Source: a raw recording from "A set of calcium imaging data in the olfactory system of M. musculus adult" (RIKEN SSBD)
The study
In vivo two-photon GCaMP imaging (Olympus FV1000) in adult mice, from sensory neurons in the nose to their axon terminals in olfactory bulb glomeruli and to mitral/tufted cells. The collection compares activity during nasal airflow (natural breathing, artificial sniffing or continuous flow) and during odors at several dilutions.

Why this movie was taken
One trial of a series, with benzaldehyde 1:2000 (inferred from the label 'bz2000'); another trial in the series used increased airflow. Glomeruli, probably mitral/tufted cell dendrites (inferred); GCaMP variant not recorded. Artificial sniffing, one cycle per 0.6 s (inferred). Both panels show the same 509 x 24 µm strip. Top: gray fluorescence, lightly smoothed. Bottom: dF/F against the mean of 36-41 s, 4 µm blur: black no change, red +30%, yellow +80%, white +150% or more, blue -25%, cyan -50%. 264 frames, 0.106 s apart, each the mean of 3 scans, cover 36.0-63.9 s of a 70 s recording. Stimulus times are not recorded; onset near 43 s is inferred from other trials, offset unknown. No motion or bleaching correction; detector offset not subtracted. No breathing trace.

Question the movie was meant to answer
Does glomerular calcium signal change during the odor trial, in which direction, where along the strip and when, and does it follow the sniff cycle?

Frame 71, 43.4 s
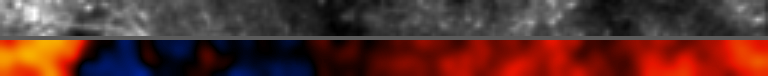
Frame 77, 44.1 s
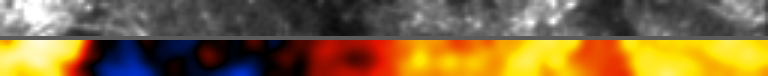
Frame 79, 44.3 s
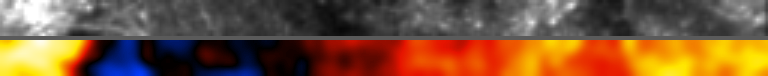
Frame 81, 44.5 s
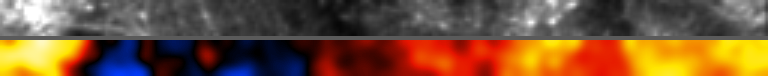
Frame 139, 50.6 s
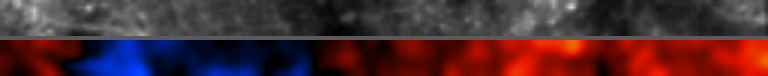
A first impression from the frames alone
Benzaldehyde silences one glomerulus's sniff-paced bursts from the first odor sniff. Seen: this territory swings about 14% every 0.6 s before odor. It misses the burst due at about 43.4 s, just as its neighbors rise, and hardly bursts again until after 55.8 s. The main effect is therefore a lost rhythm, and the lowered mean comes with it. Inference: the onset within one sniff fits either odor blocking or reducing airflow-driven activity in this glomerulus's own receptor neurons, or fast feed-forward inhibition. The block holds at about 13-16% below baseline while near-edge activity falls from about 90% to near zero. That argues against inhibition scaled to that one neighbor, although the far half stays active and could supply it. Airflow alone did not remove the bursts in the companion trial.

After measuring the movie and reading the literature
One smell silences a neighbouring glomerulus's sniff-driven bursts
In one trial in one mouse, a patch of the olfactory bulb that pulsed with every artificial sniff lost its pulses in all 20 sniff periods measured while benzaldehyde was given, although patches on both sides lit up, and it recovered afterwards; why it fell silent was not tested.

What could not be tested comes first. The cause of the silencing needs receptor-axon or glutamate imaging, drug block, a reference dye and repeat odor trials; none is available. This is one odor trial, one territory and one airflow control.

What is seen is clear. Before odor, a territory about 56-207 um along the strip pulses with each artificial sniff. During benzaldehyde the bright strand's swing is below its smallest pre-odor value in 20 of 20 sniff periods (median 19.0 to 3.8 points of dF/F), and its neuropil likewise in 20 of 20. The three other regions lose 0 of 20 each, and the same strand loses 0 of 20 in the airflow trial. By column, 73 of 77 lose more than half their rhythm, against 0 of 77. The first burst goes missing at 43.31 s, the frame in which the near region rises and one frame before the far and edge regions do. The loss is near total for about 8 s, with slight escape late in the odor (2.2% against 9.8%).

The first reader's steady 13-16% dip needs correcting: the strand rests at its usual between-burst level, about -12%, then sinks to about -22%. Afterwards its mean exceeds baseline by 21% (neuropil 16%; other regions -2 to +8%). Larger bursts follow, but the far region shows them as well (8 of 12 cycles), so that is not special to this territory.

Processing is unlikely to have made this. Averaging three scans leaves 5-6 samples per cycle and applies equally everywhere. A small axial or haemodynamic change is not excluded: fine contrast falls, the best match moves 0.25 px, and dimming follows brightness. That could deepen the mean dip more easily than erase one territory's rhythm.

Mechanism is inference and nearly tied. Loss of receptor drive (about 42%) fits the absence of a resolved lag and a block that outlasts the near region's response; reduced glutamate usually accompanies such suppression. Lateral inhibition (about 40%) fits the sustained far and edge activity, whose bursts lead by about 150-170 ms, and work linking suppression to excitation. Against it, far and edge rise after the first miss, and strand level correlates positively with the neighbours, though scattered light could do that. Intraglomerular inhibition is about 10%, artefact about 8%. These are judgements.

The nearest paper opened, PMC3578271, already reports odor-inhibited glomeruli, respiration-locked background firing, near-complete block and rebound. What remains is the sniff-resolved erasure in one territory with an airflow control. The probable source paper was unreadable and may show it. A clean single example of a known kind of response.

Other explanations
1. Interglomerular (lateral) inhibition, about 40%, practically tied. For: near, far and edge are strongly excited; far and edge stay at +24-30% and +61-68% to 55 s; their odor bursts lead the strand's expected burst by about 150-170 ms, suitable for phase-locked inhibition. Against: far and edge had not yet risen at the first missed burst, and near later fades, so a hand-over or unseen glomeruli outside the 24 um strip are needed. Strand dF/F correlates positively, not negatively, with near (+0.85), edge (+0.73) and far (+0.64), but scattered light and shared slow decay could produce this. A 0.106 s frame cannot exclude a synaptic delay, so the onset does not separate the two.
2. Intraglomerular feed-forward inhibition by weak odor input, about 10%. Fast enough; PMC8059884 found little evidence for it in vivo.
3. Artefact or mixed optical cause, about 8%: small axial shift, haemodynamic dimming or display. For: contrast loss, 0.25 px shift, dimming follows brightness. Against: the rhythm goes in 73 of 77 columns while the other three regions keep theirs in the same frames. It could contribute to the -22% mean more easily than to the lost rhythm.

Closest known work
Nearest, opened: PMC3578271 (Homma 2013). Same: odor-inhibited glomerular neuropil and juxtaglomerular cells in anaesthetised mice, benzaldehyde in the panel, respiration-locked background firing in most tested cells, firing down by a median 88% or blocked, quick recovery, rebound in 4 of 7. Differs: free breathing, odor not timed to breathing, OGB-1/Fura dyes. Left as new: only the sniff-by-sniff view of one territory's rhythm vanishing in the first odor sniff and for 20 of 20 periods, with an airflow-only control.
PMC8059884 (Moran 2021; opened in passages): suppressive tuft calcium with glutamate suppression; in the passages read, no erased air rhythm described.
PMC11908152 (opened in passages): suppressed mitral/tufted glomeruli in awake mice, benzaldehyde tested; suppression grows with excitation elsewhere, which favours lateral inhibition.
PMC6597857 (opened): inhalation-linked suppression, also by clean air.
PMC7378796 (opened): sniff-locked receptor and output neurons, inhibitory odor responses.
PMC7335155 (opened): antagonism between odors in receptor neurons; cites Inagaki 2020 on receptor-neuron inhibition (unread).
PMC13116878 (opened): airflow-driven basal map; cites inhibited glomeruli.
Less relevant, opened: PMC3610170 (27), PMC10904487 (31), PMC9352350 (32), PMC8127944 (33; cites rebound in tufted cells). Economo 2016 seen only as a citation.

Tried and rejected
In-plane motion as the cause: no whole-pixel shift, shifted control detected; subpixel search gives at most 0.25 px. Duplicated frames: none. Sniffing stopped: near, far and edge keep cycling, 0 of 20 periods lost each. Simple bleaching: signal recovers. Suppression scaled to neighbours: correlation is positive. Steady 13-16% hold: replaced by trough level deepening to about -22% in the strand. My earlier implication that enlarged bursts after odor are special to this territory: dropped, since far cycles also grow (8 of 12). Excerpting and averaging: the 3-scan mean (0.106 s) samples a 0.6 s cycle about 5.6 times and treats all regions alike, so it cannot remove the rhythm in one territory only. Baseline choice (36-41 s) rescales but does not create cycles. The narrow strip does hide neighbours, and smoothing plus scattered light mix borders. Two scripts failed in whole or part and were rerun.

